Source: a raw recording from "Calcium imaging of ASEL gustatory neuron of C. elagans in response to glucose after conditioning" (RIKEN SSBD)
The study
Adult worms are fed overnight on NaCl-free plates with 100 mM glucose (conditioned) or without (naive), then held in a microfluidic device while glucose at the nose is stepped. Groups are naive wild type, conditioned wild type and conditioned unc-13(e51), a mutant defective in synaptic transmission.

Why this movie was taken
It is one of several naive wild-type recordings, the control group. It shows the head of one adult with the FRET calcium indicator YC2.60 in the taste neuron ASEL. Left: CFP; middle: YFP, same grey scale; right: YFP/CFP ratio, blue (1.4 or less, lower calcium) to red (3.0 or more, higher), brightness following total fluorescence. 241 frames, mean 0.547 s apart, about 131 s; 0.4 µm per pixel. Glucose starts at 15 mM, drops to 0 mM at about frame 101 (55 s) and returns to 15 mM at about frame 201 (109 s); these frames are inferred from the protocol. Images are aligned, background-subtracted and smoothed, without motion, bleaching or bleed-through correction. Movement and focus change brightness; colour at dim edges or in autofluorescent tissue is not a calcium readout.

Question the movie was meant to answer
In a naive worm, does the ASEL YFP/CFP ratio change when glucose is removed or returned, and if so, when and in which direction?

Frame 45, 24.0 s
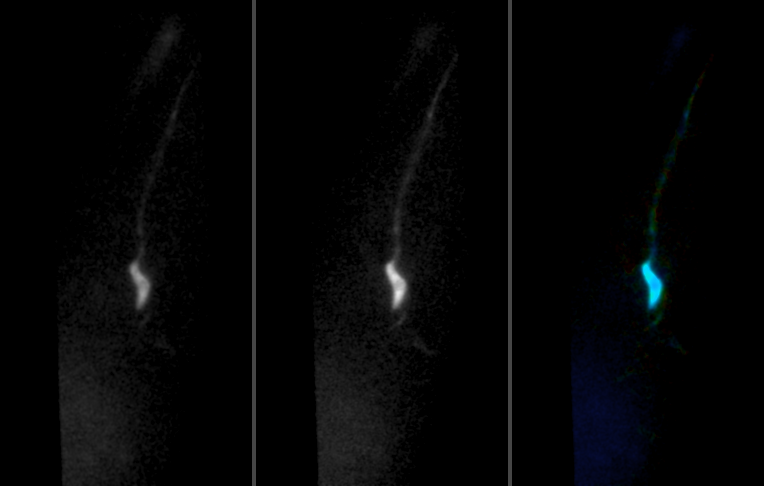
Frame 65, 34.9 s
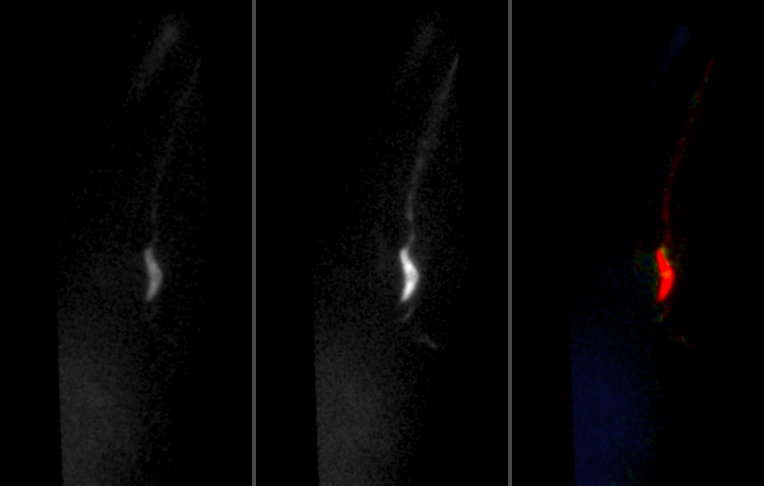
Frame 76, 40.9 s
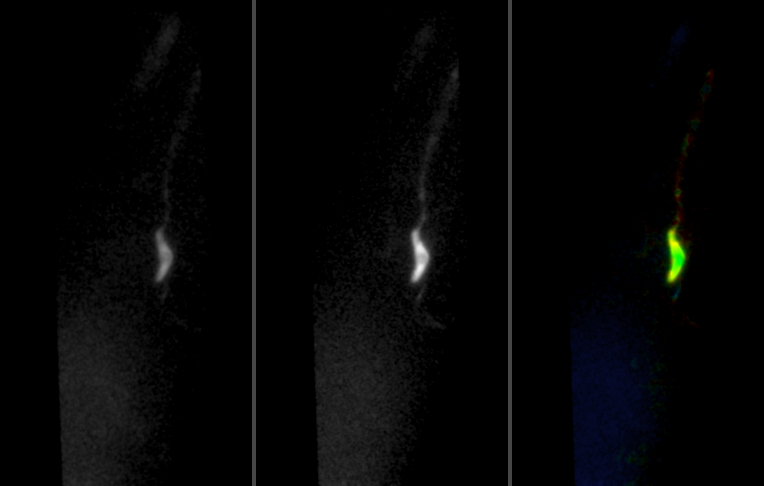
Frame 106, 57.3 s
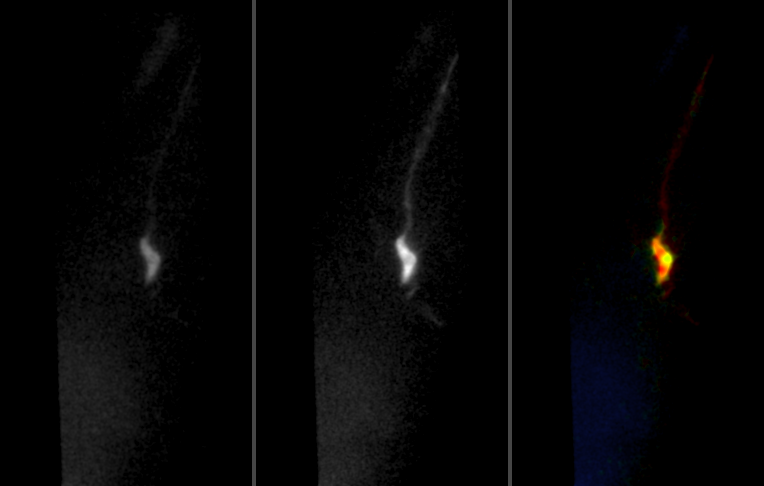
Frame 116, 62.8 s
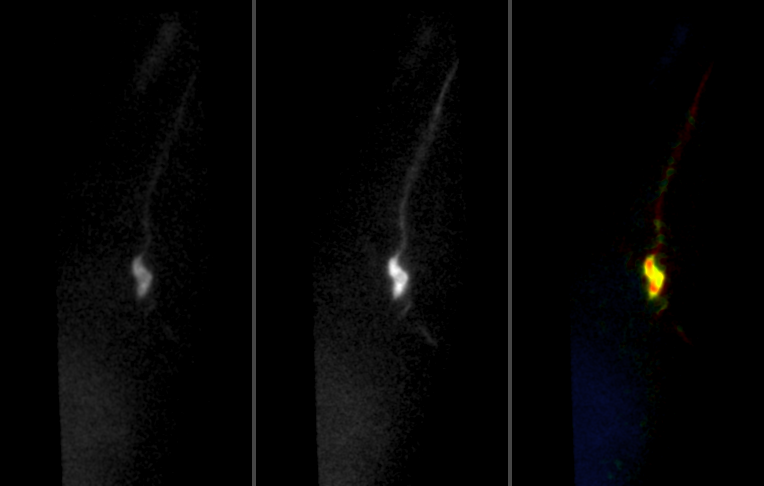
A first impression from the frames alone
Large unscheduled calcium transient in nominally constant 15 mM glucose. Seen: the ratio rises from about 1.7 at 24 s to about 2.2, pauses near 28–29.5 s, accelerates to about 3.1 at 35–37 s, then decays smoothly to 1.7 by 54.6 s. CFP and YFP change reciprocally, and most of the climb precedes the soma's movement. No step is scheduled. The two-stage climb resembles a slow ramp followed by regenerative calcium entry. Inference: intrinsic channel activity, network or peptide input, or an unlogged flow disturbance. It also shows that 15 mM glucose does not clamp ASEL calcium low.

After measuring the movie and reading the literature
A taste neuron fires before its stimulus changes
In one of four untreated worms examined, a taste neuron in what should have been steady sugar solution showed a calcium rise at least as large as its later response to sugar removal, about 20 seconds before any change was due; why it did so was not tested.

No flow record or constant-glucose recording exists here, so why ASEL fired cannot be tested. What can be tested is whether it did.

It did. In this naive worm the soma ratio leaves 1.79 near 24 s, pauses near 2.1 at 27.4-29.5 s, climbs, then steepens to 3.1 at 35-37 s and relaxes to 1.77 by 54.7 s. Pause and steepening both exceed slope error. CFP falls 31% while YFP rises about 18%. The soma core, the ratio panel's colour and the separately measured neurite agree (r 0.993, -0.991, 0.93). Background subtraction would need an error of about 0.20 of full scale to produce it; local background is several-fold smaller. Larger movement after 109 s leaves the ratio on a smooth exponential, although pose, area and brightness do explain 47% of pre-step variance.

Its size is notable: the peak exceeds every level reached in 0 mM glucose, and the rise is 1.21 times as large. It takes about 8 s to rise, against about 2 s for the real step. That argues against a glucose leak but does not exclude one: decay after the event (tau 7.3 s) matches that after glucose return (7.6 s), and the steepest slopes are not far apart (0.32 and 0.46 per s).

Other worms give mixed support. Clear unscheduled transients occur in 3 of 6 movies, this one included, and 2 of 4 naive; naive14 is weak, naive7 and the one unc-13 worm are silent. All six recordings begin elevated, so events before 10 s may be start effects; without them the count is 2 of 6, 1 of 4 naive. Those other events rise in 2.2-4.9 s, overlapping real step responses, and CFP-YFP reciprocity is poor in the moving conditioned worm. No other event had the slow two-stage rise (0 of 6).

The regenerative reading stays a conjecture. ASEL has EGL-19-dependent all-or-none depolarisation (PMC6401061), but the steep phase starts as the nose shifts at frames 62-63, after just over half of the climb. Soma and dendrite order is unresolved: the dendrite may lead slightly, within its noise.

The source (PMC10503759) is captioned as plotting averages and, in passages read, does not mention such events. Spontaneous ASK activity is known (PMC6894930), so this is a new case of a known kind. The practical consequence is for normalisation: pre-step events enter both R0 and the 0-50 s mean; my approximate metric here is 0.26, against 0.40 with the transient replaced by floor. Scoring all archived worms for pre-step events after 10 s is the obvious next count.

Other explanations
(1) Flow or mixing disturbance lowering glucose: about 25%. For: ASEL responds to glucose decrease, decay matches glucose return, no flow log, other events have step-like rises. Against: slow rise and overshoot here; times differ between worms; no nose displacement at 24-32 s. (2) Head-movement-coupled, proprioceptive or network input: about 15% as trigger, about 35% as contributor to the second phase. For: steepening at frames 61-65 coincides with nose shift at 62-63; pose, area and brightness explain 47% of pre-step variance. Against: the climb begins about 9 s earlier; frame-to-frame motion correlation only 0.11. Overlaps with the best explanation. (3) Focus, motion, saturation, background or processing artefact: under 3% for this event; less excluded elsewhere (in conditioned WT3 dCFP and dYFP correlate at +0.8, and YFP changes 0, -8, +7% while CFP falls 17-32%; its neurite does agree, r 0.85). (4) Start-of-recording or excitation-light response: likely enough to discount the 5.5 and 8.8 s events; about 5% for the event at 24-37 s.

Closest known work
Nearest by kind: PMC6894930 (opened, passages): spontaneous ongoing activity in ASK chemosensory neurons; different cell. Nearest by data: PMC10503759 (opened, passages): same cell, sensor and stimulus; average responses, no individual unscheduled transient described where read. Nearest by mechanism: PMC6401061 (opened, passages): EGL-19-dependent all-or-none depolarisation in ASEL, but evoked by current or NaCl. PMC4577979 (opened, passages): AWC INS-1 peptide recruits ASEL to odour; evoked. PMC8429449 (opened, passages): ASEL responses to NaCl. PMC6333676 (opened, term search, no match). What is left as new: one large unscheduled ASEL transient in nominally constant glucose, with smaller or shorter ones in some other worms. The search covers only titles and abstracts of open papers.

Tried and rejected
Rejected for this event: motion or focus, saturation and repeated frames, background error, ROI choice or display colour, one shared procedural time in every worm. Not supported: two-stage rise as a general feature (0 of 6 other events); dendrite-first or simultaneous initiation (unresolved; my first draft said simultaneous); synaptic dependence (one unc-13 worm). Unusable: step rise time in conditioned WT3 (0.0 s), because fluctuations overlap the step. Searches for spontaneous ASEL activity gave no direct report.

